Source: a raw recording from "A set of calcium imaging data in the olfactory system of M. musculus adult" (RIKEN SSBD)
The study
In vivo two-photon GCaMP imaging (Olympus FV1000) of sensory neuron cell bodies, their axon terminals in olfactory bulb glomeruli, and mitral/tufted cells. The experiments compare activity during nasal airflow and during odors at several dilutions.

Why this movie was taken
It is one recording of that collection, and may be uneventful. It films olfactory bulb glomeruli in a living adult mouse; mitral/tufted cell dendrites are inferred as the labelled structure, and the GCaMP variant is not recorded. The odor, benzaldehyde 1:2000, is inferred from the file label 'bz2000'; artificial sniffing, one cycle per 0.6 s, is also inferred. Stimulus times are not recorded; an onset near 43 s is inferred from signal timing in sampled trials of the series, and the offset is unknown. Both panels show the same 410 x 24 µm strip (0.66 µm per pixel, enlarged 3x). Top: fluorescence in gray, lightly smoothed. Bottom: dF/F against the mean of 36-41 s, 4 µm blur: black no change, red +30%, yellow +80%, white +150% or more, blue -25%, cyan -50%. 268 frames, 0.104 s apart, each the mean of 3 scans, cover 36.0-63.8 s of a 70 s recording. Motion, bleaching and detector offset are not corrected.

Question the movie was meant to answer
Does fluorescence along the strip change during the trial, and if so when, where and in which direction?

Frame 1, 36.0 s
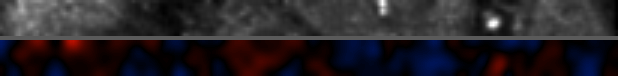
The strip crosses the glomerular layer of a living mouse's olfactory bulb, where mitral and tufted cells probably carry the GCaMP. Sensory neurons expressing the same odorant receptor converge on a glomerulus and release glutamate onto the apical dendritic tufts there. Depolarised tufts admit calcium through voltage-gated channels and NMDA receptors, so GCaMP brightens; periglomerular and short-axon cells can restrain both the sensory terminals and the tufts. In other work, airflow alone also drives some sensory neurons mechanically, so artificial sniffing can impose a rhythm before any odor arrives. Benzaldehyde, if the label is read correctly, will test which glomeruli are excited, which are suppressed, and how that sits on top of the airflow drive.

For now the tufts appear to be at rest. Resting GCaMP fluorescence fills broad, mottled patches of neuropil, probably glomeruli, separated by darker gaps that may be vessels or sparsely labelled tissue. Two compact bright structures could be a small cell body, a dendrite cut across, or debris. Weak rises and falls are scattered through the strip without filling any one patch, as expected from detector noise and perhaps spontaneous or sniff-driven activity. This moment belongs to the reference period, and one frame cannot reveal a rhythm.

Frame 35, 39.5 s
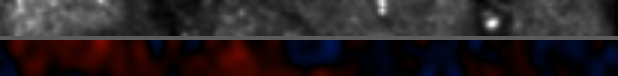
The resting tufts already pulse weakly with the inferred sniff cycle. In the brightest neuropil patch, at one end of the strip, GCaMP rises 7-11% above its mean about every 0.6 s, with highs near 36.5, 37.7, 38.3, 38.9 and 39.4 s and a weak or missing one near 37.1 s. The neuropil patch further along shares this phase, including the 37.0 s beat. The patch at the far end swings less, by about 3-5%, and in roughly the opposite phase. No glomerulus commits to a sustained response.

Airflow-driven glutamate release is the likely source: in other work the breathing rhythm reaches the bulb mainly through sensory neurons sensitive to nasal pressure (PMC8007577). Receptor-specific latency or feedforward inhibition could set the opposite phase. The two compact bright structures keep their place and shape, which argues against sideways tissue movement, although a small sniff-linked axial movement could add to swings this weak.

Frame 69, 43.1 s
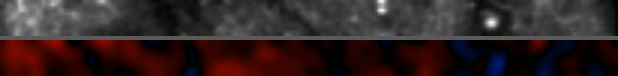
The tufts in the end patch keep pulsing with the inferred sniff cycle, and no lasting calcium rise begins there. Highs of 5-10% come at 40.7, 41.2, 41.9, 42.4 and 43.1 s, with falls to between zero and about 5% below the mean between them, so the patch averages only 1-2% above reference. The cycle near 40.1 s is weak, and the trough after it, about 10% low at 40.3 to 40.4 s, is shared by the other neuropil, as expected if one sniff delivered less airflow drive. Inhibition of a single glomerulus would not dim several patches together.

The patch further along follows the same beat. In the far-end patch a small spot stays about 15% above reference from 41.6 to 42.7 s, then fades, and the rest of that patch averages only about 4% up. A single tuft compartment or interneuron dendrite taking in calcium for a second would look like this. All of it precedes the inferred odor onset, so airflow and spontaneous input are the likely causes.

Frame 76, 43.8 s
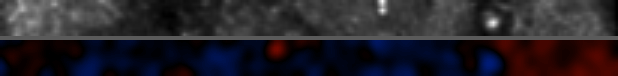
The tufts show only the resting sniff rhythm up to the last moment before any response. The end patch falls slightly below reference at 43.3 s, rises to about 6% at 43.6 to 43.7 s and dips again at 43.8 s. The middle neuropil follows it, while the far-end patch is slightly high at 43.3 to 43.4 s, slightly low at 43.7 s and about 6% up at 43.8 s.

These are the latest of about thirteen cycles near 0.6 s apart, and the far-end patch has run in roughly this opposite phase throughout. A repeated phase difference between separate patches fits airflow-driven input arriving with different receptor latencies, perhaps shaped by feedforward inhibition, better than synaptic suppression of the end patch. The phase changes abruptly at the dark gap and the compact structures do not move with the beat, so slight axial movement can contribute but is not the simplest cause. No benzaldehyde-driven excitation or suppression has appeared yet.

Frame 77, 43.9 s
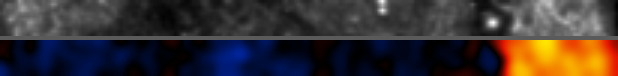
The tufts in the far-end glomerulus fire the first clear response: GCaMP there jumps from about 6% to 50-70% above reference within one 0.1 s frame. The whole patch brightens together and stops sharply at the dark gap, as expected if sensory axons sharing one receptor release glutamate onto many tufts at once. Spillover and electrical coupling between sister cells probably help synchronise them. The burst comes when this glomerulus's next resting sniff high is due, so benzaldehyde probably arrived on a sniff. In a trial of the same strip with increased airflow and no odor label, this glomerulus dims from about this moment instead, so more airflow alone is a poor explanation.

Axial movement is also a poor explanation, because the anatomy stays put and no other patch brightens. The weak rise at 43.8 s is no larger than this patch's usual highs, so it may be the start of the response or only the resting rhythm. The other neuropil sits slightly below reference, at the depth of a normal sniff trough, so lateral inhibition is not shown. The round structure beside the gap does not join in.

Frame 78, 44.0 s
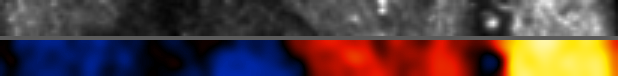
The tufts of a second glomerulus, across the dark gap from the first, now join in: their GCaMP goes from about 2% below reference to about 25% above it in one frame, patchily 15-35%, while the first glomerulus reaches about 100%. Had the two risen together at different strengths, the second should already have been visibly raised at 43.9 s, so it probably starts about 0.1 s later. Weaker receptor drive would take longer to bring its tufts to threshold; receptor latency or early feedforward inhibition by periglomerular cells could also delay them.

The gap and its round structure stay dark between them, so scattered light is unlikely to carry the signal across. The new response stops at the oblique border with the dimmer neuropil, and its patchy interior may reflect uneven dendrite recruitment or two adjoining glomeruli.

Beyond that border the neuropil and the end patch are about 10% low, close to their usual sniff troughs, so lateral inhibition cannot be read from this frame. With increased airflow instead of odor, both areas brighten by 25-35% at this moment, which makes an airflow change alone an unlikely cause of the pattern here.

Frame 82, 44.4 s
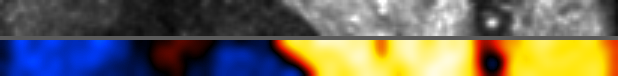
The tufts of the two excited glomeruli now peak one after the other, while those in the end patch lose calcium. The second glomerulus climbs to about 80% at 44.1 s, averages 125% and nears 150% in places by 44.2 to 44.3 s, and slips slightly at 44.4 s. The first peaks at about 115% at 44.1 s and eases to about 90%, probably the first sniff trough as sensory glutamate release fades, with feedback inhibition perhaps helping. Weaker drive, my earlier explanation for the second's delay, now looks less likely; receptor timing or early inhibition could explain it better.

The end patch falls steadily to about 20% below reference. Its next sniff high was due near 44.2 s but did not come, so this is more than a sniff-phase fall. That loss fits reduced tonic or airflow-driven input, perhaps through short-axon and periglomerular cells inhibiting sensory terminals or tufts. The middle neuropil stays only about 10% low and the strip between them is near reference, so a uniform dimming is unlikely. The landmarks stay in place, leaving only a local axial shift as a weak rival.

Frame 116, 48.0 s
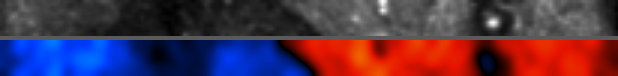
The tufts of both excited glomeruli fire a burst on every inferred sniff, and the bursts shrink from an opening peak. The first peaks at about 115% at 44.6 s and then every 0.6 s, its highs falling to about 68% and its troughs from about 65% to 30%. The second peaks at about 138% at 44.7 s but adapts faster: its bursts reach only about 65% at 46.0 s and 45-50% from 47.1 s, with troughs near 25-30%. From 45.2 s the first therefore peaks higher. Each burst in the second trails the first by about 0.15 s. Sensory neuron adaptation and presynaptic inhibition of their terminals probably reduce glutamate release from sniff to sniff, but its repeated return implies that the odor is still being drawn in.

The end patch settles about 25% below reference and the neuropil beside the oblique border about 15%. Their resting sniff pulses almost vanish, so suppression removes airflow-driven signal as well as the mean. Suppression does not relax as the excited bursts shrink, so their output alone probably does not set it. In other work, suppressed mitral/tufted calcium nearly always came with reduced glutamate input (PMC8059884), which favours lost airflow drive or inhibited sensory terminals.

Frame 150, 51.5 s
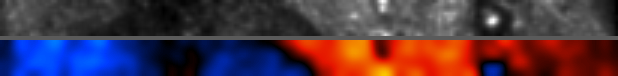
The tufts of the two excited glomeruli keep bursting on every sniff but now adapt differently. The first still loses strength: its highs fall from about 67% to 42% above reference and its troughs from about 25-35% to 10-15%. The second has stopped adapting and alternates between about 25% and 50% at each cycle, its mean near 35-40%. Loss of odor would not easily explain this split, so benzaldehyde drive probably persists. The first glomerulus's sensory neurons may adapt faster, or local inhibition may restrain its tufts more.

Suppression becomes slightly less uniform. The end patch stays about 25% low, but the neuropil beside the oblique border recovers from about 15% to 10-12% low even though its excited neighbour does not weaken, so that neighbour is unlikely to set its suppression directly.

The round structure shifts by about 1.5 µm, mostly between 48 and 50 s, so slow drift may contribute to the weakest changes. Drift would not reproduce separate bursts in two glomeruli every 0.6 s.

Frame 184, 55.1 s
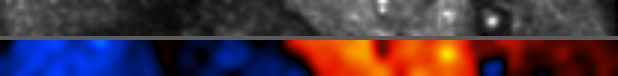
The tufts of the second glomerulus stay locked to the inferred sniff cycle about 11 s after their first burst, with almost no further adaptation. GCaMP swings from about 27% to 50% above reference every 0.6 s, its mean steady near 39%. GCaMP falls by nearly half between sniffs, so calcium must enter anew on each one; fresh receptor input probably supplies it, with dendritic glutamate release amplifying each burst. A small spot near the dark gap pulses at the same beat, from about 35% to 65-75%, probably a tuft compartment that takes in more calcium than its neighbours.

The first glomerulus also keeps bursting about 0.15 s ahead of the second, but it continues to weaken: its highs fall from about 39% to 28% and its troughs from 10-15% to under 10%.

Suppression eases slightly, from about 25% to 20% low in the end patch and from about 12% to 8% beside the oblique border. Both areas carry faint pulses of only a few percent in phase with the second glomerulus, from residual airflow drive or stray light. They brighten when it bursts, the opposite of fast lateral inhibition.

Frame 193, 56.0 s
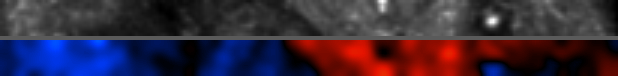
The tufts of both excited glomeruli fire what looks like the last burst of a long sniff-locked series. The first reaches about 28% above reference at 55.3 s, after some twenty bursts, and is back near zero by 55.8 s. The second is still low then and peaks at about 55% at 55.6 s, keeping its usual lag, before falling to about 20% at 56.0 s, below every earlier trough. Staggered peaks with stable anatomy argue against movement, and the repeated order probably reflects receptor latency or early inhibition.

The first glomerulus does not burst again at 55.9 s, when its next sniff is due. One missing beat after such a regular train suggests that benzaldehyde drive is being withdrawn. A trial of the same strip with increased airflow instead of odor also loses its response near 56 s, which supports a common end to the stimulus.

The small bright spot follows the second's swing, reaching about 80%. The end patch stays about 20% low throughout. The neuropil beside the border recovers slightly as its neighbour peaks, the opposite of fast lateral inhibition.

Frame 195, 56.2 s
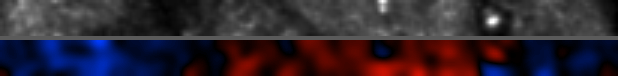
The tufts on both sides of the response now head back toward rest together, as if the drive that excited some and restrained others has been withdrawn. The second glomerulus fades from about 20% to 10% above reference and fires no burst at 56.2 s, when its next is due; the first slips slightly below reference. Meanwhile the end patch recovers from about 18% to 9% low, and the neuropil beside the oblique border goes from about 8% low to 5% above. These opposite changes build over two frames with the anatomy in place, so a shared brightness change is unlikely.

Benzaldehyde is probably ending: glutamate release falls in the excited glomeruli while restraint lifts elsewhere. The overshoot beside the border could be rebound firing or returning airflow input. Each excited glomerulus has now missed its expected burst, and the end patch recovers well beyond its small pulses during suppression, so one ordinary sniff phase is a poor explanation.

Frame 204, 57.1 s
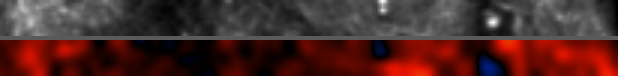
The end patch's tufts are now released from their roughly 12 s suppression: GCaMP climbs from about 9% low to reference by 56.6 s, then reaches about 10-15% above it by 57.1 s, strongest toward the outer edge, where it averages about 20%. The overshoot suggests more than inhibition lifting; rebound firing or restored airflow-driven glutamate release may contribute.

The neuropil beside the oblique border falls to slightly below reference by 56.5 s, jumps to about 18% above at 56.8 s, and fades again by 57.1 s. With 56.3 s, that makes two highs at the inferred sniff spacing, as large as or larger than its resting pulses, so airflow drive is returning there. The first glomerulus is still near or below reference at 56.8 s, then rises to about 18% at 57.1 s, restoring the opposite phase it showed at rest.

The second glomerulus reaches its lowest level, about 4%, at 56.4 s and recovers only to about 15%, mainly toward the dark gap. Benzaldehyde withdrawal with airflow drive resuming is the best account, because the resting rhythm reappears once the odor pattern collapses.

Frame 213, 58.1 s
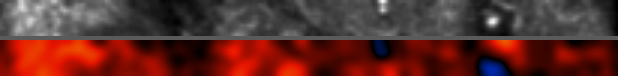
The tufts outside the excited pair pulse with the inferred sniff cycle again. The neuropil beside the oblique border rises to about 14% above reference at 57.4 s, is near reference by 57.6 s, and reaches about 22% at 57.9 s. With the highs at 56.3 and 56.8 s, that makes four pulses about 0.6 s apart. Airflow-driven glutamate release is the likely source, freed as benzaldehyde-driven suppression lifts.

The end patch climbs on the same beat, to about 26% at 57.4 s and 29% at 58.0 s, with a dip to about 18% at 57.6 s. Its pulses are no larger than at rest, so the added height is a raised tonic level, perhaps rebound excitability or stronger background input. The first glomerulus runs nearly opposite: about 10% at 57.4 and 58.1 s, about 20% at 57.6 to 57.7 s. Those pulses are several times its resting swing, although the phase relation is the one it had before odor. Different receptor latencies or feedforward inhibition could set this phase. The second glomerulus stays near 10%, with little pulsing.

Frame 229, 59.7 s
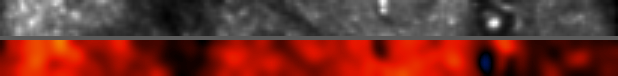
The tufts of the end patch keep pulsing together with those of the neuropil beside the oblique border, while the first glomerulus pulses in antiphase, the same arrangement as before the odor. End-patch GCaMP is about 29-36% at 58.0, 58.6, 59.2 and 59.7 s, and falls to about 15-20% between. The neuropil beside the border alternates between about 20% and 3-10%, extending its series to seven highs about 0.6 s apart, which matches the inferred sniff. The first glomerulus peaks at about 17-25% at 58.3, 58.9 and 59.5 s and is near reference at 59.2 s.

Airflow-driven glutamate release with different receptor latencies could set these phases. The first glomerulus keeps the same fine texture at its highs and lows, and its pulses scale with its brightness, so sniff-linked tilt or axial movement is a weaker explanation than calcium.

The second glomerulus climbs from about 12% to 28% by 59.7 s, near an end-patch high; one high point cannot show renewed drive.

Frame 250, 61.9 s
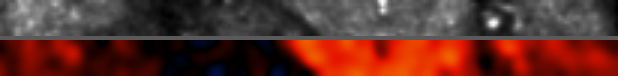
The tufts of the second glomerulus now build a renewed, sustained response. GCaMP climbs from about 28% to 45% at 61.5 s, with a hot spot near the dark gap at about 60%, and stays near 36-40% at 61.9 s. Small pulses of about 5-10% ride on the climb and peak near 60.3 and 61.5 s, with the end patch, so this glomerulus has rejoined that sniff phase while its tonic level rises. Resumed airflow-driven glutamate release, amplified by dendritic release and slow tufted-cell depolarisation, could drive the climb; returning odor cannot be excluded.

The neuropil beside the oblique border weakens meanwhile: its highs fall from about 20-23% at 60.3 to 60.4 s to 17% at 61.0 s and 11% at 61.5 s, and it is at reference by 61.9 s. The end patch drops to about 12% then. Lateral inhibition could contribute, but 61.9 s is also when a sniff trough is due. The first glomerulus still runs in antiphase, near reference at 60.3, 61.0 and 61.6 s and about 18% at 61.9 s.

The round structure has returned close to its reference level but sits slightly to one side, while the glomerular border stays sharp, so drift alone is unlikely.

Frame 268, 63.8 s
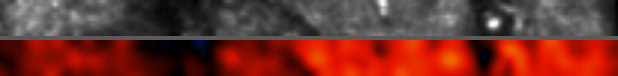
The tufts keep pulsing with the inferred sniff cycle to the end of the movie, while the second glomerulus's renewed response crests and eases. Its GCaMP rises from about 38% to 50% above reference at 62.9 s, then falls to about 30% by 63.8 s. The small spot near the dark gap nears 80% at the crest, probably a tuft compartment that repeatedly takes in more calcium than its neighbours.

The neuropil beside the oblique border rebounds to about 20% at 62.2 s while the second glomerulus stays strong, so its low at 61.9 s was a sniff trough rather than lateral inhibition. It and the end patch peak together at 62.2, 62.7 and 63.4 s. The first glomerulus still alternates with them, and its highs grow from about 18% to 34%, as expected if airflow-driven glutamate release is strengthening there. Its fine texture stays the same from highs to lows, so breathing-linked tilt is a weak rival.

The renewed activity is not a simple return to rest. In a trial of the same strip with increased airflow instead of odor, the second glomerulus ends slightly below reference, so the late climb may be an after-effect of benzaldehyde or a change in background input.

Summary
Receptor-matched sensory axons release glutamate onto mitral/tufted dendrites within each glomerulus, while local interneurons restrain terminals and tufts; GCaMP reports the resulting calcium. Before 43.8 s the tufts already pulsed by a few percent with the inferred 0.6 s sniff, the far-end glomerulus nearly opposite to the rest. At 43.9 s that glomerulus jumped to 50-70% above reference, and its neighbour across the dark gap followed at 44.0 s. They peaked near 115% and 138%. Both then burst on every sniff, about twenty times. The first shrank steadily to highs of 28%; the second adapted within about 3 s and then cycled between 25% and 50%. Meanwhile the opposite end patch lost about 25% and the neuropil beside the oblique border about 15%, and their own sniff pulses nearly vanished. The first glomerulus missed its beat at 55.9 s and the second at 56.2 s, and suppression lifted. The end patch then rose to about 35% at its highs, resting phases returned, and the second glomerulus built a renewed response averaging 50% at 62.9 s. Odor-driven excitation with suppression elsewhere, followed by resumed airflow drive, is the likeliest account.

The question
Yes: fluorescence changes clearly, in both directions and by place. The far-end glomerulus rises at 43.9 s and its neighbour at 44.0 s, while the end patch falls from about 44.1 s; the pattern collapses between 55.9 and 56.6 s, and at 63.8 s most of the strip is above reference. The percentages include an uncorrected detector offset, so the true fractional changes may be larger. Slow drift of 1-2 µm competes only with the weakest slow changes. Stimulus times are unrecorded, but a trial of the same strip with increased airflow changes at the same two moments, supporting a window of about 12 s. Airflow alone does not reproduce this pattern: there the far-end glomerulus dims, while the end patch and the neuropil beside the border brighten at onset. One trial of each kind cannot show repeatability, and no blank trial is shown.

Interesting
1. The first glomerulus leads the second by about 0.15 s on every odor sniff, yet the second starts stronger, adapts faster, then holds while the first keeps fading. Timing, strength and adaptation are therefore separable, perhaps through receptor latency, adaptation and early inhibition. Confidence is good for the order, low for its cause; repeat sniff-timed trials at several dilutions, with faster scanning and GABA receptor block.

2. Odor suppresses the end patch and nearly abolishes its sniff pulses, although airflow alone excites it at onset. Lost airflow drive at the sensory terminals is plausible: in other work, suppressed mitral/tufted calcium nearly always came with reduced glutamate (PMC8059884). Confidence is good for the suppression, low for its mechanism; image glutamate and calcium together, with and without airflow, while silencing short-axon cells.

3. Neighbouring glomeruli pulse in nearly opposite phases before and after odor. The phase switches sharply at the dark gap, and pulses leave fine texture unchanged, so receptor-specific airflow timing is more likely than tilt. Confidence is moderate; record sniff pressure beside a calcium-insensitive reference fluorophore, vary the sniff period, and stop nasal airflow while natural breathing continues.

